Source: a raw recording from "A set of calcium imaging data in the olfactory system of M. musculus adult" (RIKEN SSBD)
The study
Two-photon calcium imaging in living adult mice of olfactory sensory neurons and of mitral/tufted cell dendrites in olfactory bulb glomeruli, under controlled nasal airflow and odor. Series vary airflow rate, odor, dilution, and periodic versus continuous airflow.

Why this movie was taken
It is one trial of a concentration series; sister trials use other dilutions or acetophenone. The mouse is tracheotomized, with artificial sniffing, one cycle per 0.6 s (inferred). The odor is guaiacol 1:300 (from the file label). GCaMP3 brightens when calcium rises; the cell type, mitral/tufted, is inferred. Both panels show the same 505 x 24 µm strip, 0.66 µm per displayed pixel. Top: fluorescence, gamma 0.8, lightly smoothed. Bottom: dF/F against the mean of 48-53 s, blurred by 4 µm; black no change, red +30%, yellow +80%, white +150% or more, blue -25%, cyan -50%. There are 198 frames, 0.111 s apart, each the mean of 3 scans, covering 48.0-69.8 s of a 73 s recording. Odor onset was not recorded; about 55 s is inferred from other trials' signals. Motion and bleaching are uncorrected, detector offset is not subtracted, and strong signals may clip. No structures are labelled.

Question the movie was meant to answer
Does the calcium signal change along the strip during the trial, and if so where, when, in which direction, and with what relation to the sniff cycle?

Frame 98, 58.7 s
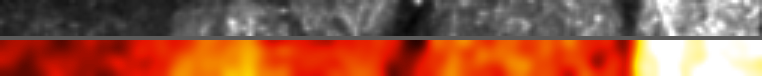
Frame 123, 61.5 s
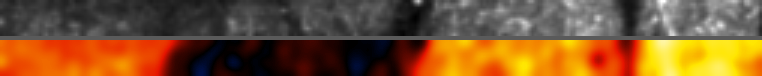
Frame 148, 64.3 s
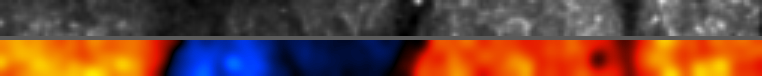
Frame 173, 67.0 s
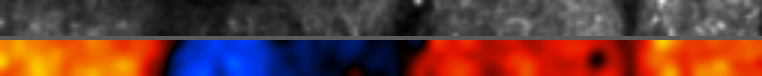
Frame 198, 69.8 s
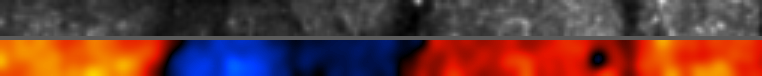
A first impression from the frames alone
A glomerulus strongly excited by guaiacol sinks below its resting level for about 8 s and nearly loses its sniff rhythm. Frames: these tufts respond first, peak near 68%, then cross baseline at about 61.5 s and stay 20-25% below it to the end. Their sniff ripple drops from about 17 to 4-5 points, while adjacent tissue stays 50% above baseline or keeps rippling. Notes: in the sister acetophenone trial they fall to a similar level during odor but recover within about a second. Inference: the common level could be a floor reached when airflow-driven receptor input stops, with the duration set by the odor. Desensitized sensory neurons, presynaptic inhibition of their terminals, or sustained tuft hyperpolarization could each do this. Loss of rhythm together with resting calcium favours lost input over added tonic inhibition alone.

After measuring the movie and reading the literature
Odor-excited glomerulus goes quiet after the odor
In one trial from one mouse, a patch of smell-relay tissue that guaiacol strongly excited fell well below its resting calcium level afterward, lost most of its sniff rhythm, and stayed low for at least 8 seconds until the clip ended; why is untested.

The decisive tests cannot be run here: no sensory-terminal imaging, no guaiacol repeat, no receptor block, and the clip ends before recovery. What follows is seen in one mouse and two trials, one per odor; its cause is untested.

A glomerulus-like patch strongly excited by guaiacol falls below its resting calcium level afterward. It peaks at +68%, sags during the response, crosses baseline at 61.5 s and stays near -21% to 69.8 s. Its swing per sniff falls from 17.8 to 4.0 units, then grows to 5.8 although the mean stays low. The remaining rhythm exceeds noise and keeps roughly its resting phase. With the sniff rhythm subtracted, this patch also responds first, by one or two frames; my cruder threshold had suggested otherwise.

The field as a whole does not dim: three regions stay 30-54% above baseline. Sideways movement is about a tenth of a display pixel, and the unblurred gray panel agrees. Blur or averaging could not produce the dip; a local depth change cannot be measured.

In the acetophenone trial the patch is suppressed during odor and back near rest by 62.1 s. Its fibrous neighbour, excited this time, undershoots to about -14% with reduced rhythm, weakened by drift. Over both trials, 3 of 7 excited region-trials undershoot and 2 of 7 also lose over half their rhythm. Four do not undershoot, including the most excited, so this is no rule for excited glomeruli.

Taking the acetophenone level as a silent floor, about 20% of the resting elevation and 19-33% of the rhythm remain. That suits lost airflow-driven excitation, and the sag suits sensory adaptation; I favour this at about 45%. But the match depends on the floor (56% of level remains with none), fails during odor and late in the clip, and the patch never reaches that floor. In acetophenone the dim end loses rhythm with little change in level. Presynaptic inhibition, rectified tuft inhibition and lingering inhibitory guaiacol remain open. The first reader's inference that rhythm loss favours lost input is therefore only partly supported.

The nearest opened paper, PMC8059884, links suppressed mitral/tufted calcium to reduced glutamate around the odor. Peripheral adaptation after long odor is known (PMC4585128). Against the input account, nerve lidocaine in rats spared breathing-locked firing (PMC3166066). What may be new is the long below-rest phase with loss of the no-odor rhythm. The likely source paper was unavailable; its Figure 6 or S6 may plot it.

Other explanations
None of 1-3 is excluded.

1. Presynaptic (GABA-B or D2) inhibition of sensory terminals, about 17%. For: also reduces level and rhythm together. Against: at least 8 s without recovery of the mean is long. No terminal data.

2. Lasting postsynaptic inhibition or afterhyperpolarization of the tufts, about 17%. For: follows the glomerulus's own excitation; rectification and GCaMP3 nonlinearity could shrink the rhythm. Against: G4, excited most, stays elevated.

3. Lingering guaiacol that inhibits G1 directly or through active neighbours, about 16%. For: three regions stay 30-54% above baseline to the end, and acetophenone can inhibit G1. Against: no dip precedes G1's excitation (residuals no lower than -1.2 SD from 54.4 s), though rapid onset could hide one; the fibrous patch undershoots after acetophenone with neighbours near baseline.

4. Local depth change or other artefact, about 5%. For: depth not measurable, no correction. Against: structure kept, neighbours brighter, no splice or saturation.

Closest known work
NEAREST, PMC8059884 (opened by passages): mouse glomerular glutamate and MT calcium; suppressive MT responses often accompany glutamate below baseline, attributed possibly to sensory adaptation, receptor inhibition or external tufted cells. Same: below-rest MT signal fitting reduced drive. Differs: suppression was scored up to 0.5 s after odor. Left as new: a long post-excitation undershoot with most of the no-odor rhythm lost, in 2 region-trials.

PMC4585128 (opened): 30 s odor lowers later glomerular responses for minutes while nerve-evoked responses are spared, supporting peripheral adaptation. Differs: tests new odor pulses, not resting level or airflow rhythm.

PMC3578271 (opened by passages): odor-inhibited juxtaglomerular neurons resume rapidly after odor; resembles G1 in acetophenone.

PMC3027679 (opened by passages): rat; stopping nasal airflow removes the slow respiratory LFP. No odor aftereffect in the passages read.

PMC3166066 (opened by passages): nerve lidocaine spares spontaneous firing and its respiratory locking; against the input account.

PMC7335155 (opened by passages): odor antagonism in sensory neurons; bears on rival 3 only.

PMC7378796, PMC8127944, PMC3610170 (opened by passages): no matching aftereffect in the passages read.

PMC6666444 (Lecoq 2009) and PMC4299258 (Connelly 2015): not available.

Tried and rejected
- Exact common floor: rejected (31.8-32.2 versus 26.0, CIs separate).
- Simple proportional loss: only near-true with floor about 26, and it fails during odor and late in the clip.
- Resting ripple alone sets the undershoot: reversed sign in acetophenone; bins are spatially correlated, so p-values are not used.
- My own earlier rejection of 'respond first': withdrawn after removing the sniff rhythm.
- Pre-excitation dip in G1: none seen.
- Neighbour excitation as sole cause: G1 recovers promptly after acetophenone.
- Drift, bleaching, splice, saturation: rejected for G1.
- First analysis script failed and was rerun; two last searches were refused, quota spent.

